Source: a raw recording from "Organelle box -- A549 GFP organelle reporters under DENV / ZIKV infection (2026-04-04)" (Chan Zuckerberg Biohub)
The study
Live human A549 lung adenocarcinoma cells, each well carrying one GFP-tagged organelle marker, were imaged in 3D every 6 hours on a spinning-disk confocal under three conditions, one well each for this marker: uninfected, Dengue virus and Zika virus. The set is a general survey of organelles during infection, and this field was not chosen for what it shows.

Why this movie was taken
It is one of nine fields of the Zika virus well (D3) with GFP-tagged EDC4, a marker for P-bodies. Left panel: GFP, shown as the archive's maximum projection, which may not span the whole cell depth; gamma 0.7, fixed contrast, brightest parts can saturate. Right panel: label-free phase of the same field, one plane. Five frames, at 0, 6, 12, 18 and 24 h after the first frame; filming began a few hours after virus was added, dose not given. 0.352 µm per pixel. No channel reports which cells are infected. Cells can move, divide or detach unseen between frames. Bleaching, drift and focus are not corrected. Fields of one well may overlap and are not independent replicates.

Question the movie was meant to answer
Do the distribution and brightness of the EDC4 reporter, and the appearance of the cells, change over 24 h in a Zika-virus-treated well, and if so how?

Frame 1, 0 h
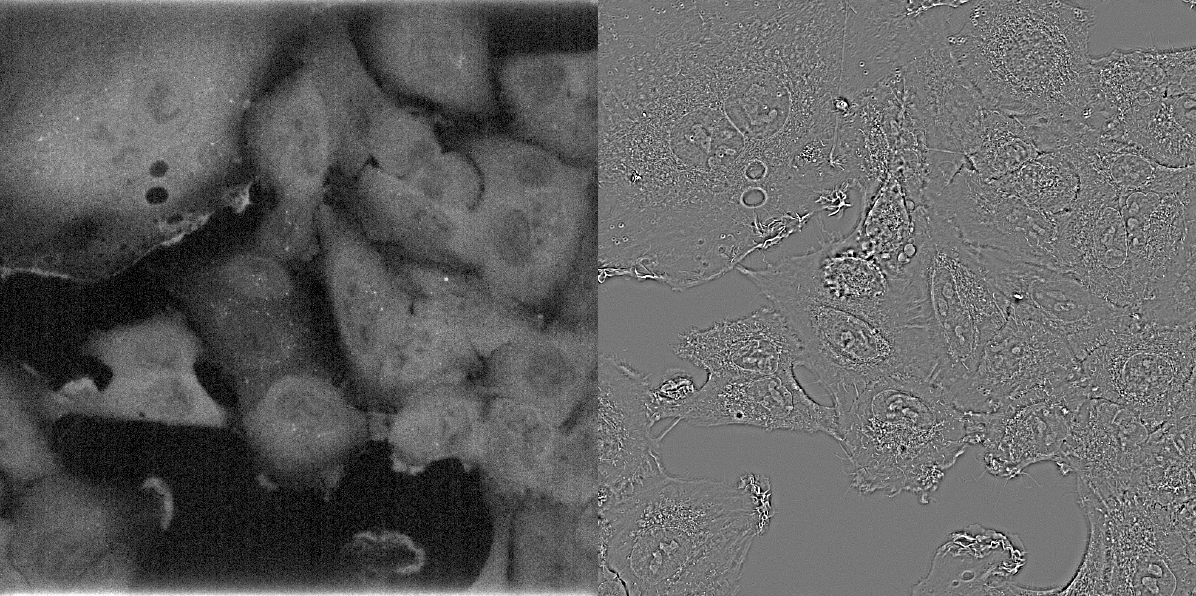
These A549 lung epithelial cells carry GFP-tagged EDC4, a scaffold that helps the decapping enzyme DCP2 and its activator DCP1a remove the 5′ cap from mRNA, exposing it to the exonuclease XRN1. With repressed mRNA, these proteins condense into P-bodies, which exchange components with a dissolved pool. Zika replicates its RNA genome in the cytoplasm. In other work, XRN1-resistant flavivirus RNA fragments associate with decay factors such as DDX6 and EDC3 (PMC13336449), and related flaviviruses disrupt P-bodies (PMC3939463). The experiment asks whether this reporter's pool or condensates shift during infection.

At this first time point, already hours after virus addition, most visible EDC4 signal is diffuse through the cell bodies and overlaps the nuclei, though projection and autofluorescence may contribute. P-bodies, if the small puncta are such, are few and faint; they stand out best in the dim central region, perhaps because its soluble background is low, and some lie over a compact cell there. Expression varies between neighbours.

Most cells are spread and attached, with ruffled edges facing open ground. One very large cell contains at least two nuclei and two round vacuoles that exclude the reporter. Two compact, granular cells with blebbed margins touch each other near the centre and are similarly dim; they may be daughters just finishing division, or stressed cells. None of this identifies infection, so this frame is a baseline within the treated well, not an uninfected control.

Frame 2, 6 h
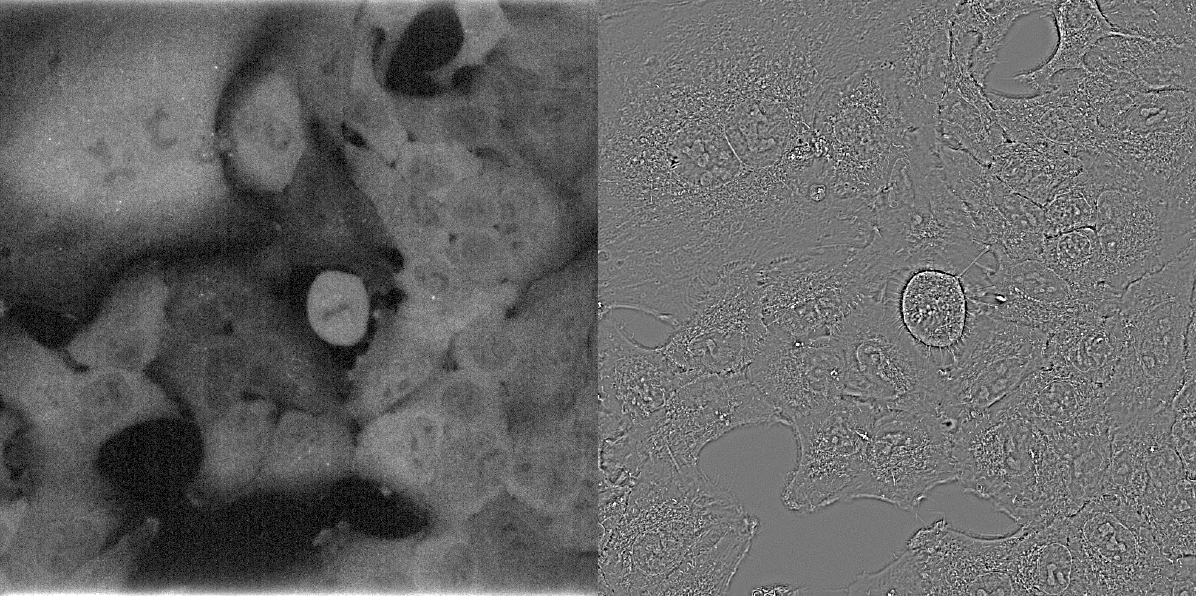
At least one cell is dividing: it has rounded up for mitosis, and its condensed chromosomes show as a narrow bar that excludes EDC4, consistent with a metaphase plate seen edge-on. With the nuclear envelope normally gone by this stage, the reporter fills the cell around the chromosomes. The cell looks bright probably because rounding makes it thicker, not because it has made more EDC4. No distinct P-bodies stand out in it; in other work they disassemble in mitosis, though the bright diffuse pool could hide faint ones.

Neighbours have closed much of the open ground by spreading or migrating, perhaps helped by divisions between frames. The large multinucleate cell has lost its two round vacuoles. The compact, granular cells are no longer recognisable, so they may have respread, divided or detached.

Elsewhere EDC4 remains mostly diffuse, with sparse puncta, fewer apparent in the dim central cell, though focus could contribute. The layer is still growing, with no clear Zika effect.

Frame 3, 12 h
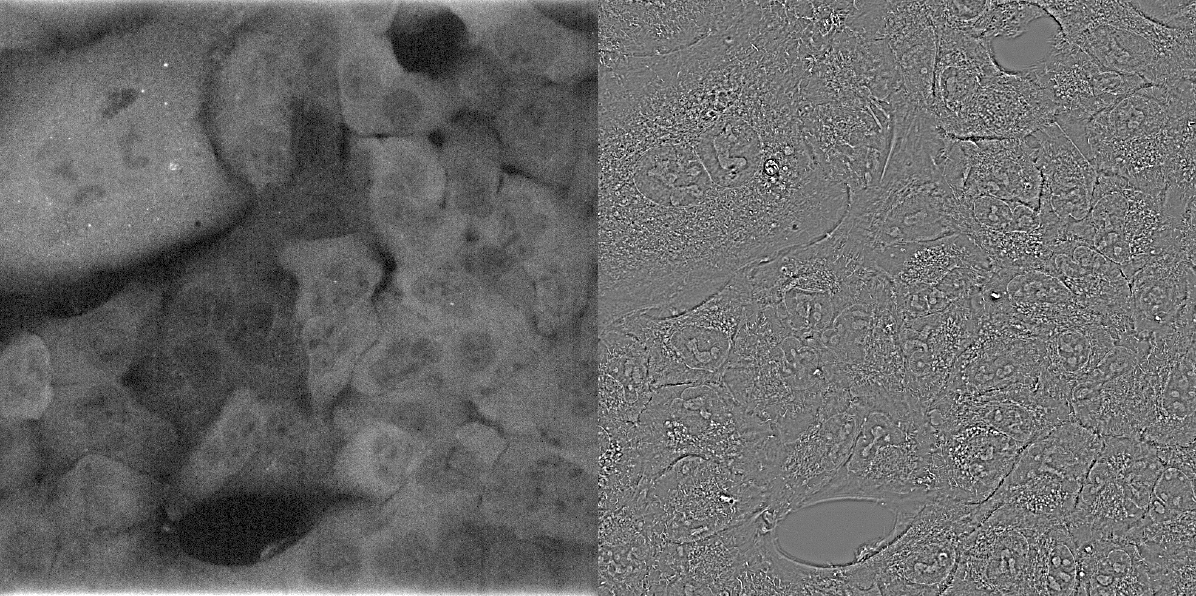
The giant cell has opened an irregular, reporter-poor zone beside its nuclei, the first sign that its cytoplasm is changing. This zone, roughly 13 µm long, lies outside both nuclear outlines and excludes EDC4 more strongly than the nucleoli do. It coincides with a cluster of coarse, contrasty bodies in phase, so it is probably packed vacuoles or other swollen organelles that displace cytosol. Elsewhere EDC4 remains largely diffuse. The fainter dark patches inside the nuclei match nucleoli, so the reporter, or background light, fills the nucleoplasm but not these dense bodies. On the other side of the nuclei a bright cluster coincides with a refractile granule, so it may be autofluorescent lysosomal material rather than P-bodies; the cell's other isolated puncta remain candidates. In the dim central region puncta have become harder to find, which could mean fewer P-bodies, but lower signal or focus could do the same.

The cell that was in metaphase has most likely finished dividing: in its place two flattened, attached cells lie side by side with similar EDC4 levels and interphase nuclei, as expected if daughters share one cytoplasmic pool. The division itself fell between frames. The layer is nearly confluent: one gap has closed, a larger one has shrunk to a smooth-edged oval, and another persists near the field's edge. Spreading and proliferation therefore continue despite virus exposure. Nothing here separates a Zika effect from crowding.

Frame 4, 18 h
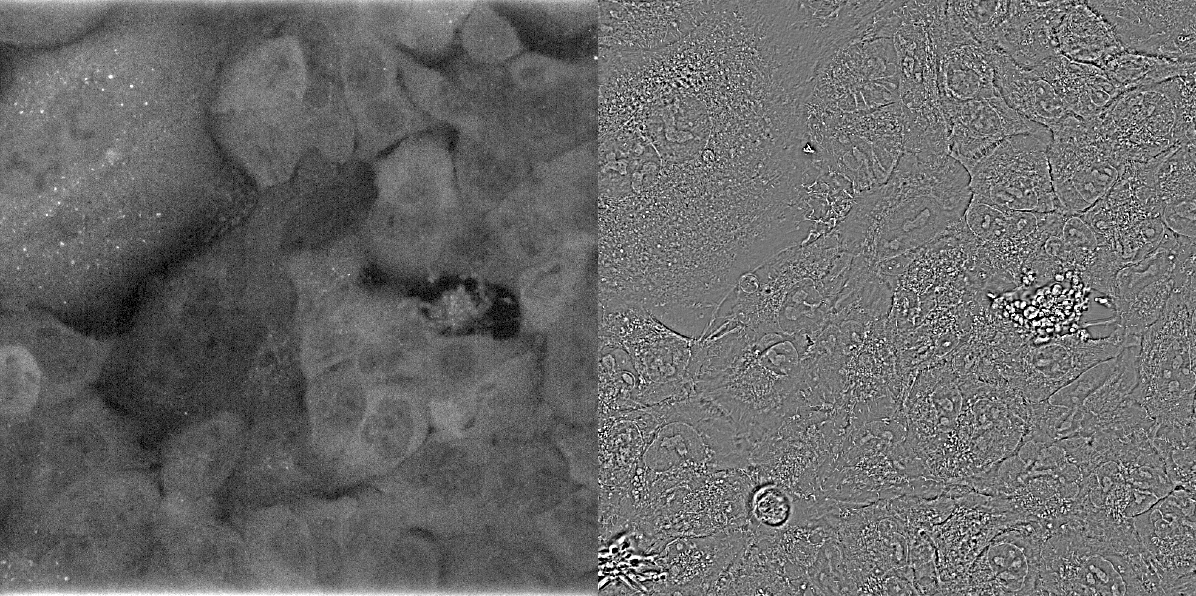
The giant cell now holds dozens of bright EDC4 puncta, where only about 15 stood out at 12 h. Reporter may have moved from its dissolved pool into P-bodies, as happens when more mRNA is repressed. The rise is largely confined to this cell, which argues against a field-wide optical change. However, it is thick and has shifted, so depth may contribute. Many of the puncta also sit on small granules that are dense in phase. A large P-body might look like that, but so would a lysosome, so autofluorescence is a real alternative. The cell's coarse granules have spread along one side of the nuclei, while the compact reporter-poor zone seen there earlier is no longer distinct, so its cytoplasm is still being rearranged. The dim central cells show only sparse specks, and most others remain diffuse.

At least one cell has apparently died: a cluster of refractile blebs about 20 µm across sits in a reporter-poor gap, with thin strands still reaching the neighbours, resembling apoptotic shrinkage. Similar material lies in one corner. A rounded body without matching bright EDC4 is probably dead or floating, though mitosis remains possible. Meanwhile neighbours have covered both the last large oval gap and the one near the field's edge.

Zika can kill cells, but crowding or light stress could too, and neither change identifies infection.

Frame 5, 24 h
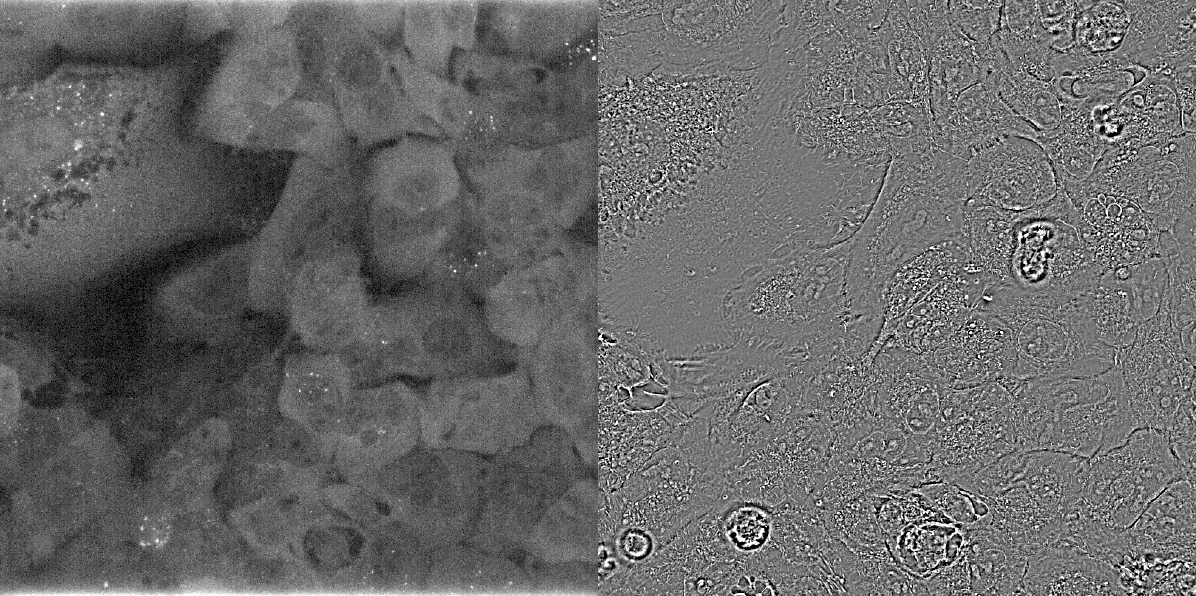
The giant cell is pulling its organelles inward while its reporter-filled outer cytoplasm apparently stays spread. The granular zone in view has shrunk to about half, though part of the cell lies outside the field. Granules and most EDC4 puncta now crowd the cell centre, bordered by irregular holes that exclude EDC4 and follow coarse bodies in phase, probably swollen vacuoles and more widespread than the single zone at 12 h. Zika-driven, ER-derived vacuolation is known in other work (PMC6971992), but general stress could also explain this.

Vacuole-like spaces are not limited to this cell. Sharply outlined, reporter-free crescents cap an elongated body and lie beside others among the ordinary-sized cells. One forms a ring around a rounded body whose EDC4 signal matches its surroundings; this could be an engulfed cell, living or dead, or a cell with large vacuoles of its own.

Puncta have also appeared in several ordinary-sized cells. One central cluster surrounds the nucleus of an attached, interphase-looking cell, the best candidate for new P-bodies. Another coincides with a rounded refractile body, so it may be autofluorescence in a dying cell. More such bodies are present. The earlier bleb cluster has gone from its place, and neighbours have largely closed its gap; a refractile body nearby could be its remains.

Over 24 h, most EDC4 stayed diffuse; bright puncta, widespread vacuoles and apparent death rose late, in a subset. Without infection labels, Zika remains only one possible cause here.

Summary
EDC4 links the decapping machinery that commits mRNA to decay, and moves between a dissolved pool and P-bodies as the supply of repressed mRNA changes. In this Zika-treated field, the tagged EDC4 was mostly diffuse from 0 to 12 h, with sparse faint puncta. The A549 layer meanwhile kept growing: one cell was in apparent metaphase at 6 h, probably leaving two daughters by 12 h, and spreading and proliferation covered the last large gaps by 18 h. A giant multinucleate cell changed first. At 12 h it had a reporter-poor zone of coarse bodies beside its nuclei, and at 18 h it held dozens of bright puncta, perhaps reporter moving into P-bodies. At 18 h at least one other cell had apparently died in a cluster of blebs. By 24 h the giant cell's granules and most puncta crowded its centre beside reporter-free holes, probably vacuoles. Puncta and vacuole-like spaces had appeared among ordinary cells, and more refractile, probably dying or dead, bodies were present. Most cells stayed attached, with diffuse EDC4.

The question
The movie answers it partly. EDC4 distribution changed in a minority of cells: puncta were sparse at 0 to 12 h, abundant in the giant cell at 18 h, and present in several cells at 24 h. Many puncta sit on granules that are dense in phase, so some may be autofluorescent lysosomes rather than P-bodies; early puncta in uninfected cells do the same. Diffuse brightness showed no clear field-wide rise. The giant cell looked dimmer at 24 h, but bleaching, thickness and focus could explain that. Cell appearance changed through crowding (6 to 18 h), vacuolation (one zone at 12 h, widespread at 24 h) and apparent death (18 and 24 h). This movie alone cannot attribute these changes to Zika, because it has no infection label. Comparison fields favour a link to the treated well: two other Zika fields also gained bright puncta and many refractile bodies by 24 h, while three uninfected fields became confluent with few of either. With one well per condition, a well effect remains possible.

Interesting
1. In the giant cell, a reporter-poor zone of coarse bodies (12 h) came before the rise in puncta (18 h) and the inward gathering beside wider vacuole-like holes (24 h). Organelle swelling may therefore precede mRNA repression, as in ER stress from infection or other damage. The order is fairly sure in this one cell at 6 h spacing; its cause, and whether the early zone is the same kind of vacuole, are unknown. Test: faster imaging, then staining for DCP1a, viral envelope and an ER marker, with untagged cells as an autofluorescence control.

2. A rounded body sits inside a reporter-poor ring at 24 h, and the 18 h bleb cluster has vanished from a largely closed gap. Neighbours may engulf dying or living cells, which could also pass virus on. Confidence is low, since corpses can detach or drift and the ring could be a vacuole within one cell. Test: 3D membrane and lysosome labels, with a phagocytosis inhibitor.

3. The reporter signal overlaps interphase nuclei but spares nucleoli. EDC4 has a nuclear fraction in other human cells, where it aids DNA repair, and GFP-tagged EDC4 can be nuclear (PMC5840268), so part of this may be real; cleaved GFP or autofluorescence might also contribute. The overlap is clear, but cytoplasm above and below could produce part of it. Test: optical sections, untagged cells, and a GFP blot of nuclear and cytoplasmic fractions.

